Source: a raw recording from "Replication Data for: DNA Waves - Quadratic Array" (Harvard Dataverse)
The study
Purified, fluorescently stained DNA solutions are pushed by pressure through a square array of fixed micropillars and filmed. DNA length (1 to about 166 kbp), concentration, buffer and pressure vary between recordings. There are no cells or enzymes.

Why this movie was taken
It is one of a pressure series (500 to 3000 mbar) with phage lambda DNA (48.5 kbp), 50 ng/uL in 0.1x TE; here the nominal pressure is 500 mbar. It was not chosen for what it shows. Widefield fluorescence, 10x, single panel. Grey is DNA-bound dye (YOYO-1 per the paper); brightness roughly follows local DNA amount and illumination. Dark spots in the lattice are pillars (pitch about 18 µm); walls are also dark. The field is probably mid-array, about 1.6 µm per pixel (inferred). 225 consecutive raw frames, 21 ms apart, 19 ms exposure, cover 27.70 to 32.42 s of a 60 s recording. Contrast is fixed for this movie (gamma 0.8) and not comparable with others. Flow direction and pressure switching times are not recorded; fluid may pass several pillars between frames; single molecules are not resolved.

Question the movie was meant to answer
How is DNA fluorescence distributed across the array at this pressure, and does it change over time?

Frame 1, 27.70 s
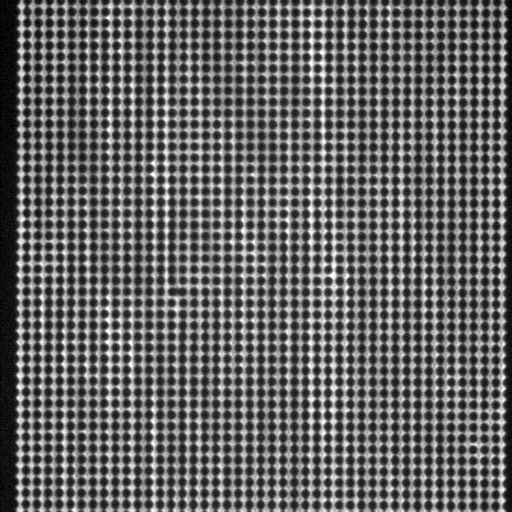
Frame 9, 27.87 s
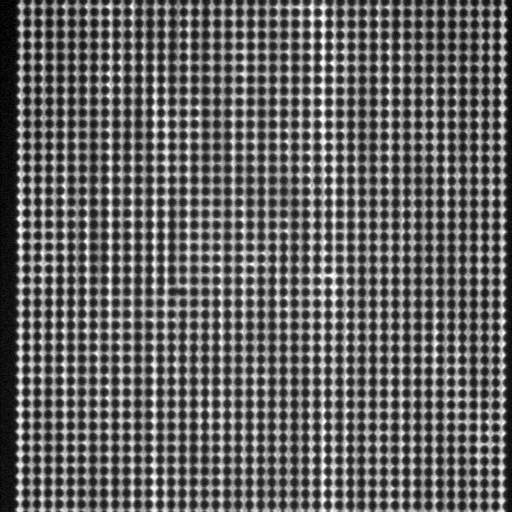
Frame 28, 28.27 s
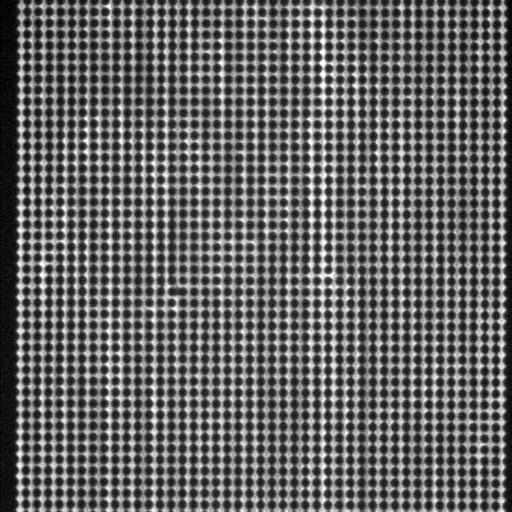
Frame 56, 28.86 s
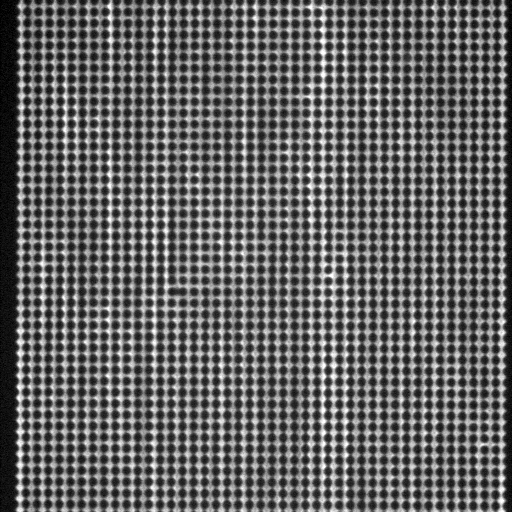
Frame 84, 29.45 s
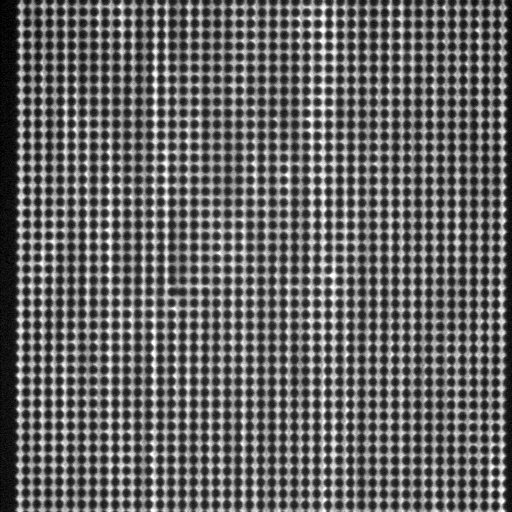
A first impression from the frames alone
The obstruction sorts DNA from its fluid: rich upstream, poor downstream for more than twenty pillars. The blocked lane carries about a tenth less DNA signal beyond the bridge than before it, the gaps just upstream are rich, and the deficit reaches the field edge (seen; figures from the notes). Incompressible creeping flow should close around one blocked gap within a few pillars, and a uniformly mixed, passively carried solute would keep its concentration while doing so (established). A long wake therefore suggests either that DNA leaves its streamlines near the obstacle, by stretching, steric hold-up or elastic migration, or that the bridge rearranges an already uneven supply (inference). The notes describe the wake but not this constraint. It would mean that one defect acts as a DNA concentrator.

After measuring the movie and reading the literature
A blocked gap diverts DNA into one neighbour
At one bridged pair of pillars in one movie, most of the blocked lane's bright DNA core moves into the lane on its left and does not return within the view, leaving the lane beyond the block about 10% dim and its left neighbour about 15% bright, with no sign that DNA is concentrated overall.

In one field of a DNA-filled pillar array, a dark bridge joins two pillars and closes one gap. The first reader claimed that the lane beyond it stays DNA-poor for more than twenty pillars, so that the obstruction sorts DNA from its fluid. The decisive tests, a small dye, flow reversal and a second bridge, cannot be run here.

The observation holds for this one bridge at 500 mbar. Brightness patterns move upward at about 4 mm/s, so above is downstream. Relative to nearby lanes, the blocked lane falls from about 1.03 to 0.87-0.91 and stays there to the field edge; gaps just upstream are briefly rich. It is dimmer downstream in 224 of 225 frames. Three fields without a bridge, at other pressures, show no such step. At 3000 mbar the same bridge does not make the lane poor, so the poor lane repeats in 0 of 1 movies; the left neighbour's gain repeats in 1 of 1. This also argues against a lighting fault. The dimming is strongest in the lane core; over whole cells it is only about 1.8 SD of ordinary lane changes.

The left neighbour gains about what the blocked lane loses, and the pair's total changes by under 1%. Three-lane totals rise by 2-3%, and unrelated groups vary by about 5%, so a small net concentration cannot be excluded; none is shown.

Natural fluctuations serve as a tracer. At the bridge, the blocked lane alone of 37 lanes continues more strongly in a neighbour (r 0.48) than in itself (0.20); at two other cuts, 0 of 74 lane tests do so. The lane splits: its left and centre pass to the left neighbour, while its right part and the left margin of the right neighbour fill the lane beyond. That last assignment came after seeing the map. I infer that DNA-poor margin fluid refills the lane, as in plasma skimming.

A long wake is then expected, since lambda DNA diffuses well under a micrometre during the crossing (estimate). What needs explaining is why the core does not return. Slow Newtonian flow past a fore-aft symmetric block would restore it (established). Elastic stress, an asymmetric bridge, a wider leftward shift, or an uneven supply could all contribute; changes in lanes -4 to -2 favour the wider ones. Depth rearrangement is hidden in widefield projection.

The source paper could not be opened. The nearest opened paper, PMC10893274, describes stripes, DNA-poor zones and steady depletion set by pillar arrangement, but no single-defect lane change.

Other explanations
1. Illumination, background or an optical film: about 2%. The lane is not dim at 3000 mbar, the step sits at the bridge, and moving fluctuations change lane there.

2. Passive reshuffling of an uneven supply: about 35% as contributor. For: lane -2 arrives rich (1.13) and lane -3 poor, stripes fill the field, and the result differs at 3000 mbar where incoming stripes differ. Against: lanes -1, 0, +1 arrive nearly even (0.98, 1.03, 1.02), so within-lane or depth structure is needed.

3. True sorting of DNA from fluid with net concentration: about 15%. For: no solvent tracer; three-lane totals rise 2-3%; at 3000 mbar the pair of lanes -1 and 0 rises from 0.997 to 1.070 in pores and 1.022 to 1.043 in whole cells. Against: at 500 mbar the pair changes under 1%, and every change lies within the group SD of about 5%. Lane speeds vary (3.7-5.7 rows per frame), so flux is not balanced.

4. Asymmetric bridge, or wider leftward drift (geometry, not elasticity): about 40% as contributor. For: one-sided gain, same sense at 3000 mbar, diagonal band in row gaps through the bridge, changes in lanes -4 to -2. Against drift alone: the other lanes from -6 to +8 shift by at most 2 px at the bridge.

5. Downward flow: excluded.

Rivals 2 and 4 can be causes of the best explanation, so percentages overlap.

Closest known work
Nearest opened: PMC10893274 (passages and captions). Same: lambda DNA in the same array family; vertical stripes; DNA-poor stagnant zones along the flow; in disordered arrays, steady depletion set by local pillar arrangement. Differs: no blocked gap, no lane-transfer measurement, 400 ug/mL in 5x TE. Left as new: a measured one-way handover at a single defect in a regular array, n = 1.

PMC10603618 (opened in part): triangular pillars; DNA-depleted dead zones and vortices, side-by-side streams stay unmixed when waves are suppressed. Differs: no defect wake.

PMC5038815 (title and opening only): plasma skimming from a cell-poor margin. Same kind of idea; blood cells, designed bifurcation.

PMC6102238 (title and opening only): blocked pores affect neighbours in colloid filtration; concerns clog growth.

PMC10203338 (title and opening only): polymer pore clogging; no downstream concentration map in what was read.

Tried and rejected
- Static optical cause: rejected (3000 mbar).
- Recovery length: none to fit.
- Exact conservation, as I first wrote: narrowed to within about 5%.
- 'The blocked lane's DNA does not come back', as I first wrote: narrowed to the left and central part of the lane.
- Whole-lane transfer matrix: lane 0 to -1 only 0.18-0.24, near its null maximum of 0.24; sub-lane columns were needed.
- Scanned maxima far from the diagonal reach about 0.4 by chance, so named pairs with a time-shift null were used.
- Could averaging, gamma or excerpting create it? Averaging cannot make the lane change of moving fluctuations, and the dimming is in 224 of 225 frames. Gamma was undone; saturation slightly lowers lane -1. The 4.7 s excerpt and single field cannot show whether the stripe lasts longer or farther. Widefield depth projection could hide a depth rearrangement within a lane and is not excluded.

